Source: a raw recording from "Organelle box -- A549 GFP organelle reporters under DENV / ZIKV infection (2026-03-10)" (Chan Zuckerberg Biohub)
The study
Live A549 human lung adenocarcinoma cells, each well carrying one GFP-tagged organelle marker, were imaged in 3D every 6 h on a spinning-disk confocal: two uninfected wells, one with Dengue virus and one with Zika virus. The collection allows organelle markers and cell form to be compared between conditions over time. This field was not chosen for what it shows and may be uneventful.

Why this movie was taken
It is an uninfected control field (well A5) for the G3BP1 marker. Left: GFP-tagged G3BP1, listed as a marker for stress granules, as a maximum projection that may not span the cells' whole depth; gamma 0.7, fixed contrast, brightest parts may saturate. Right: label-free phase reconstructed from brightfield, one plane. There are only 4 frames, at 0, 6, 12 and 18 h after the first; filming began a few hours after virus was added to the infected wells. Scale 0.353 µm per pixel. Cells can move, divide or detach unseen between frames. Bleaching, drift and focus are uncorrected. Fields of one well may overlap and are not independent replicates.

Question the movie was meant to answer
Without virus, how are the G3BP1 signal, the cells' shape and their number in the field at each time point, and do they change over 18 h?

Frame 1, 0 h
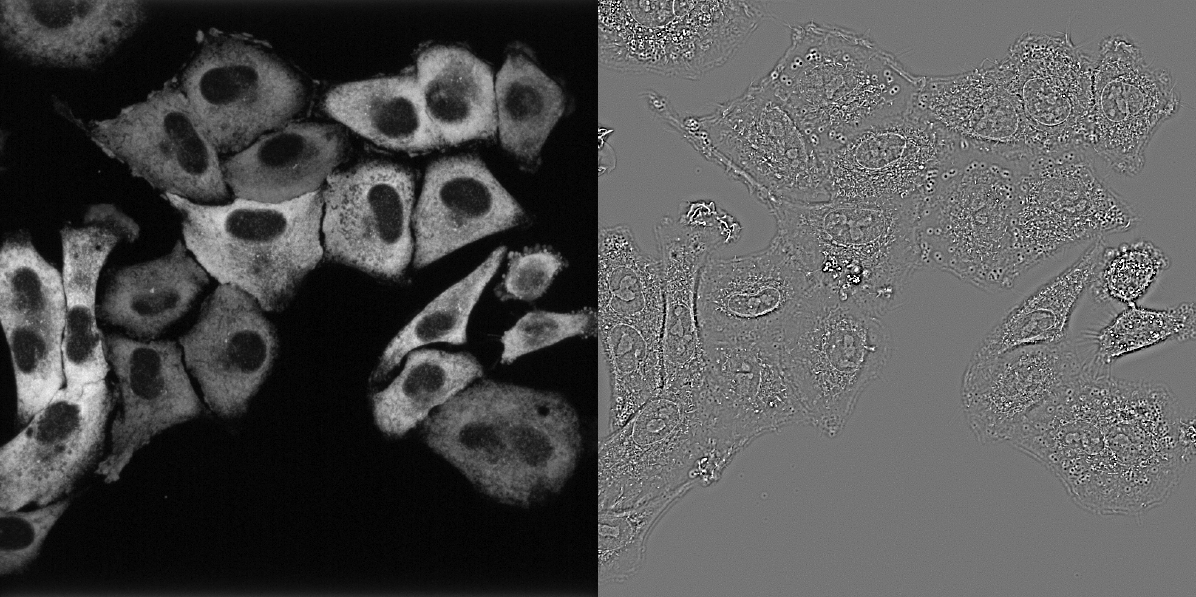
G3BP1 is an RNA-binding protein that normally stays dispersed in the cytosol. In other work, when stress releases mRNAs from polysomes, G3BP1 helps them condense into stress granules [PMC10824102]. Flaviviruses are known to interfere with this response [PMC6613768], so these uninfected A549 cells set the baseline: how often granules appear in culture without virus.

At this first time point the cells look largely unstressed. G3BP1 fills the cytoplasm diffusely and is largely excluded from nuclei, which stand out as dark ovals. Tiny puncta sit near the nucleus in a few cells: faint in the bright cell at the centre of the colony, clearest in its dim lower-left neighbour, so they do not simply follow expression level. None shows the large, bright granules over a depleted cytosol expected of a full stress response; what these specks are is unclear. Neighbouring cells differ severalfold in brightness, probably through unequal expression of the tagged protein, with cell thickness contributing.

Roughly 22 cells, some cut by the field edge, form loose epithelial islands with open substrate left to grow into. Most are flat and spread, with thin, ruffled margins at free edges. Two have paired nuclei, so they may be binucleate. Two small, compact, blebbing cells at the right are joined by a narrow bridge in phase, and each already has a faint nuclear shadow. They are probably sisters finishing a division and starting to respread, though poor attachment could look similar.

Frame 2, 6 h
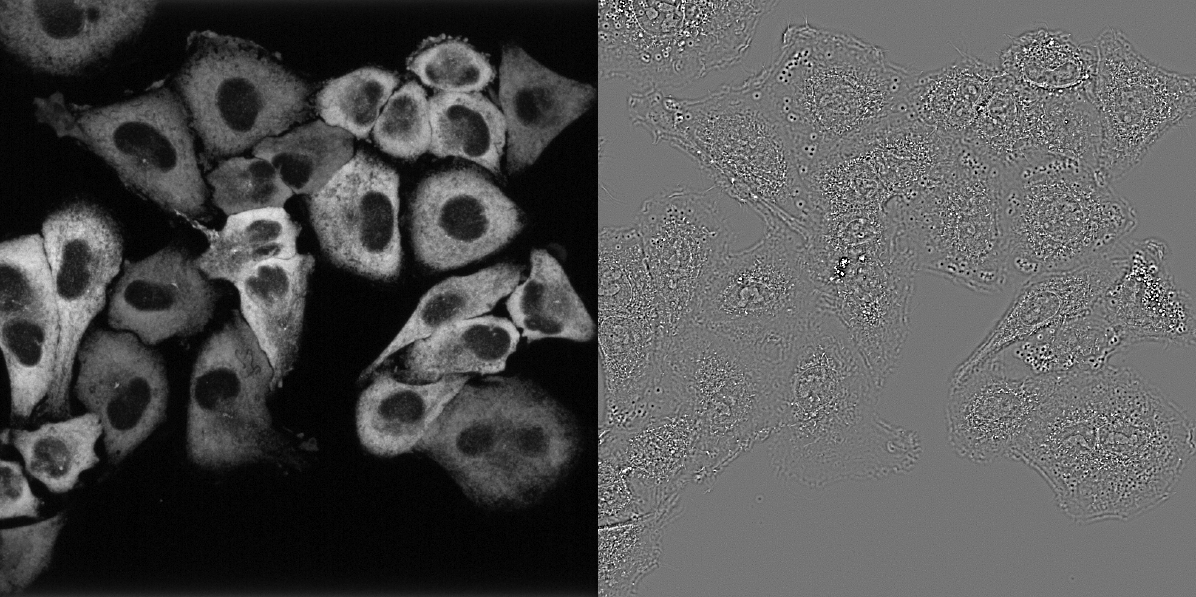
The uninfected cells are mainly proliferating and spreading. Roughly 22 cells have become about 27, consistent with around five divisions, although mitosis itself fell between frames. The bright central cell appears replaced by two bright daughters, its dim neighbour by two dim ones, the pair at the upper right by four compact cells, and the long bright cell at the lower left by two small bright ones. This match within families supports unequal tag expression as the main source of brightness differences. Several presumed daughters have notched or lobed nuclei, perhaps because they left mitosis recently.

G3BP1 remains dispersed in the cytosol, with no large granules or depletion around them. Many cells carry one or two tiny juxtanuclear specks, often beside a nuclear indentation; this could be the centrosomal region, but no marker tests that.

The two compact cells at the right have lost their blebs and bridge and spread beside each other, as sisters leaving mitosis would, and which argues against death; both remain granular in phase. The lower-right cell keeps its paired nuclei, strengthening the binucleate reading. Some cells advance broad, thin margins into open substrate, indicating active motility.

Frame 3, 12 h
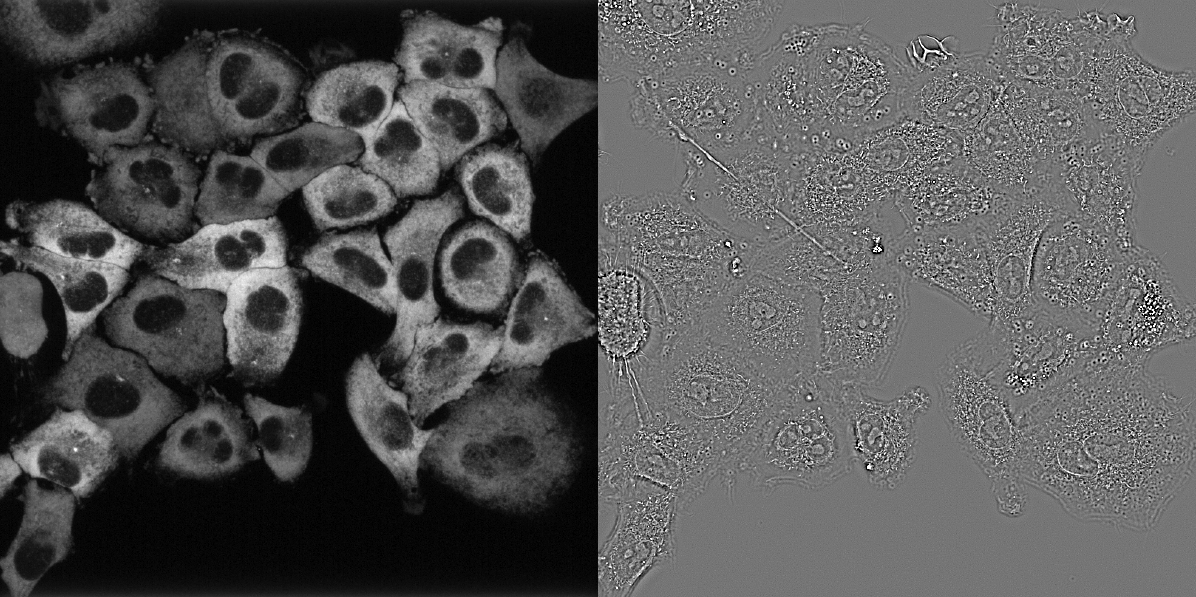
The uninfected population keeps dividing, now about 32 or 33 cells, and one is caught in mitosis at the left edge. It has rounded up and left thin retraction fibres attached to the substrate. G3BP1 fills it without a nuclear shadow, as expected once the nuclear envelope breaks down and cytosol mixes with the nuclear space. The dim cell at the lower margin appears to have become two similarly dim cells, and two broad cells right of centre appear replaced by four smaller ones. One of the dim daughters shows three separate nuclear profiles, which could be a lobed nucleus still reforming or missegregated chromosomes.

At the upper left, where two cells with single nuclei lay 6 h ago, one cell now holds two well-separated nuclei. Beside it lies a flat, blebbed body of similar G3BP1 brightness with no visible nucleus. A division that left both nuclei on one side could explain this, but fusion, overlap or a cell losing nuclear exclusion could too.

In the bright central pair, the lower nucleus has become rounder, but the upper remains deeply lobed; recent mitosis therefore may not explain every irregular nucleus. The large lower-right cell keeps its paired nuclei.

As cells multiply and spread, gaps close and more neighbours meet along tight borders. G3BP1 stays dispersed through this crowding: small juxtanuclear specks persist, brightest in one lower-left cell, but no cell develops large stress granules.

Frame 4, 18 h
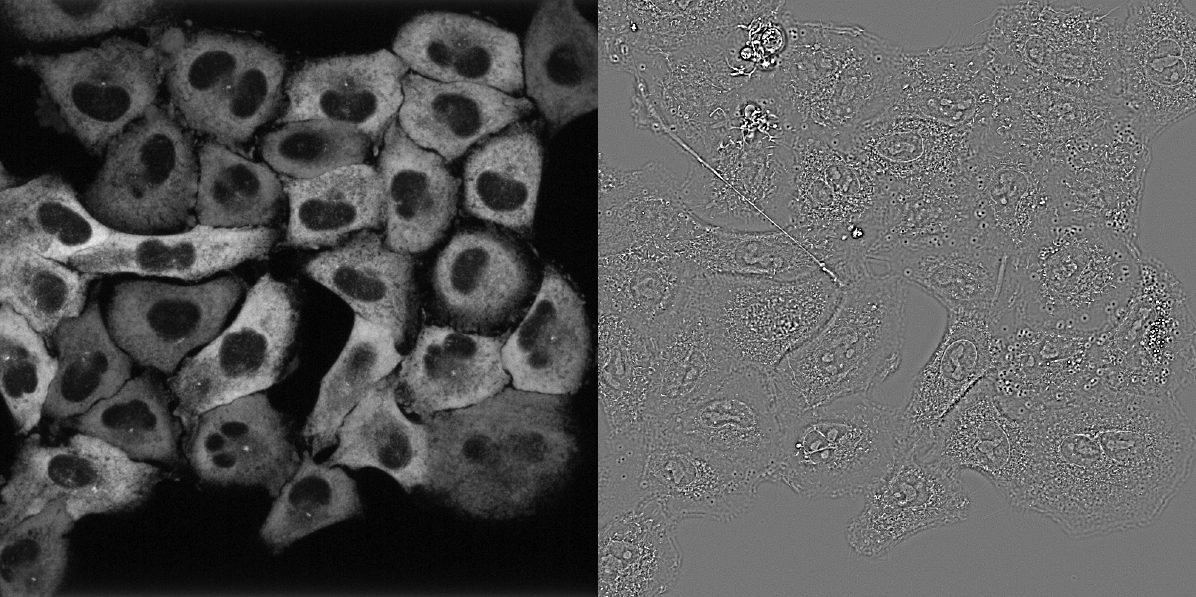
The control cells have kept dividing and moving, but the count holds at about 32 or 33: one visible division is offset by the loss of the nucleus-less body at the upper left, and cells also cross the field edges. The large, dim cell at lower left appears replaced by two similarly dim cells. No rounded cell remains at the left edge; a flat cell nearby with a dark, notched nucleus is probably a daughter that has rebuilt its envelope and again excludes G3BP1, though its sister is not identified.

Where the flat, nucleus-less body lay, its neighbours have spread in. Refractile clumps now lie there, and at least one round body among them carries G3BP1-GFP. These are therefore probably cell remnants rather than culture debris, and that body most likely broke up, although the collapse itself fell between frames. The cell beside it keeps its two separate nuclei, as expected of a true binucleate cell.

The lower cell keeps three separate nuclear profiles after 6 h, which favours a lasting abnormality, perhaps from missegregation, over a nucleus still reforming. The upper central cell has stretched between its neighbours but retains a lobed nucleus. Its dim counterpart at the lower margin has crawled roughly 25 µm into open substrate, while a pocket in the middle of the sheet remains unfilled.

G3BP1 remains dispersed, with only small specks. Across the four time points, no cell shows an obvious stress-granule response, though transient ones could fall between frames.

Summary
G3BP1 is a cytosolic RNA-binding protein. In other work, it condenses into stress granules when mRNAs leave polysomes [PMC10824102]. In these uninfected A549 cells it stayed dispersed and largely excluded from nuclei at all four time points, so the cells showed no sign of a strong stress response while they grew.

At 0 h about 22 cells formed loose islands, including two compact cells joined by a bridge, probably sisters finishing division. By 6 h there were about 27, with groups of similarly bright, compact cells suggesting recent divisions. By 12 h there were about 32, including one rounded mitotic cell at the left edge, where G3BP1 filled the whole cell body without a nuclear shadow. At 18 h the count was again about 32; a flat cell nearby, probably a daughter, had a G3BP1-excluding nucleus.

Cells spread into open substrate and met along tighter borders, covering about 42% of the field at first and 61% at the end. At the upper left, a cell with two separate nuclei appeared by 12 h beside a blebbed body with no visible nucleus. By 18 h that body was gone and refractile clumps, one carrying G3BP1-GFP, lay in its place, so it probably broke up.

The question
Answered for this field. All four frames show dispersed cytoplasmic G3BP1, differing severalfold between cells, with tiny specks but no obvious large stress granules. The same display does reveal large, bright G3BP1 puncta in a Dengue and a Zika field of the series by 12 to 18 h, so their absence here is not a display limit. The signal's distribution did not change clearly. The brightest cytoplasm dimmed by about 16% over 18 h, but two other uninfected fields, one in another well, dimmed by a similar amount, so bleaching, dilution or thinning could explain it. Cells remained mostly flat and spread but became more crowded; the mean area per cell showed no steady trend. Counts were roughly 22, 27, 32 and 32. The rise fits proliferation, but migration across the edges also contributes, so it is not a division rate. Six-hour gaps could hide transient granules, and one field cannot represent the well or establish a virus effect.

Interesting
First, small juxtanuclear G3BP1 specks recur in many cells, in dim and bright cells alike, and are clearest at 12 and 18 h. They also occur in the two other uninfected fields examined. They could be centrosome-associated protein, tiny RNA condensates or tag aggregates. I am confident they recur, but not of their identity. Co-staining for pericentrin, poly(A) RNA and endogenous G3BP1, plus cycloheximide treatment, could separate these.

Second, several cells have lobed or multiple nuclear profiles. The large lower-right cell appears paired at every time point, a lower cell keeps three profiles from 12 to 18 h, and the upper-left cell goes from one nucleus to two between 6 and 12 h and keeps both. Failed or lopsided cytokinesis, or chromosome missegregation, is plausible; I am moderately confident these features persist, but the origin of the upper-left pair is a guess. Such nuclei also appear in the other uninfected fields, so they are not peculiar to this one. A histone reporter imaged every few minutes, with a lamin stain and untagged controls, would test this.

Third, presumed sisters at 6 h share similar G3BP1 brightness, suggesting expression is inherited through division. Confidence is moderate because parentage is inferred. Short-interval lineage tracking with volume-corrected fluorescence would test it, and arsenite could show whether expression level alters granule formation.

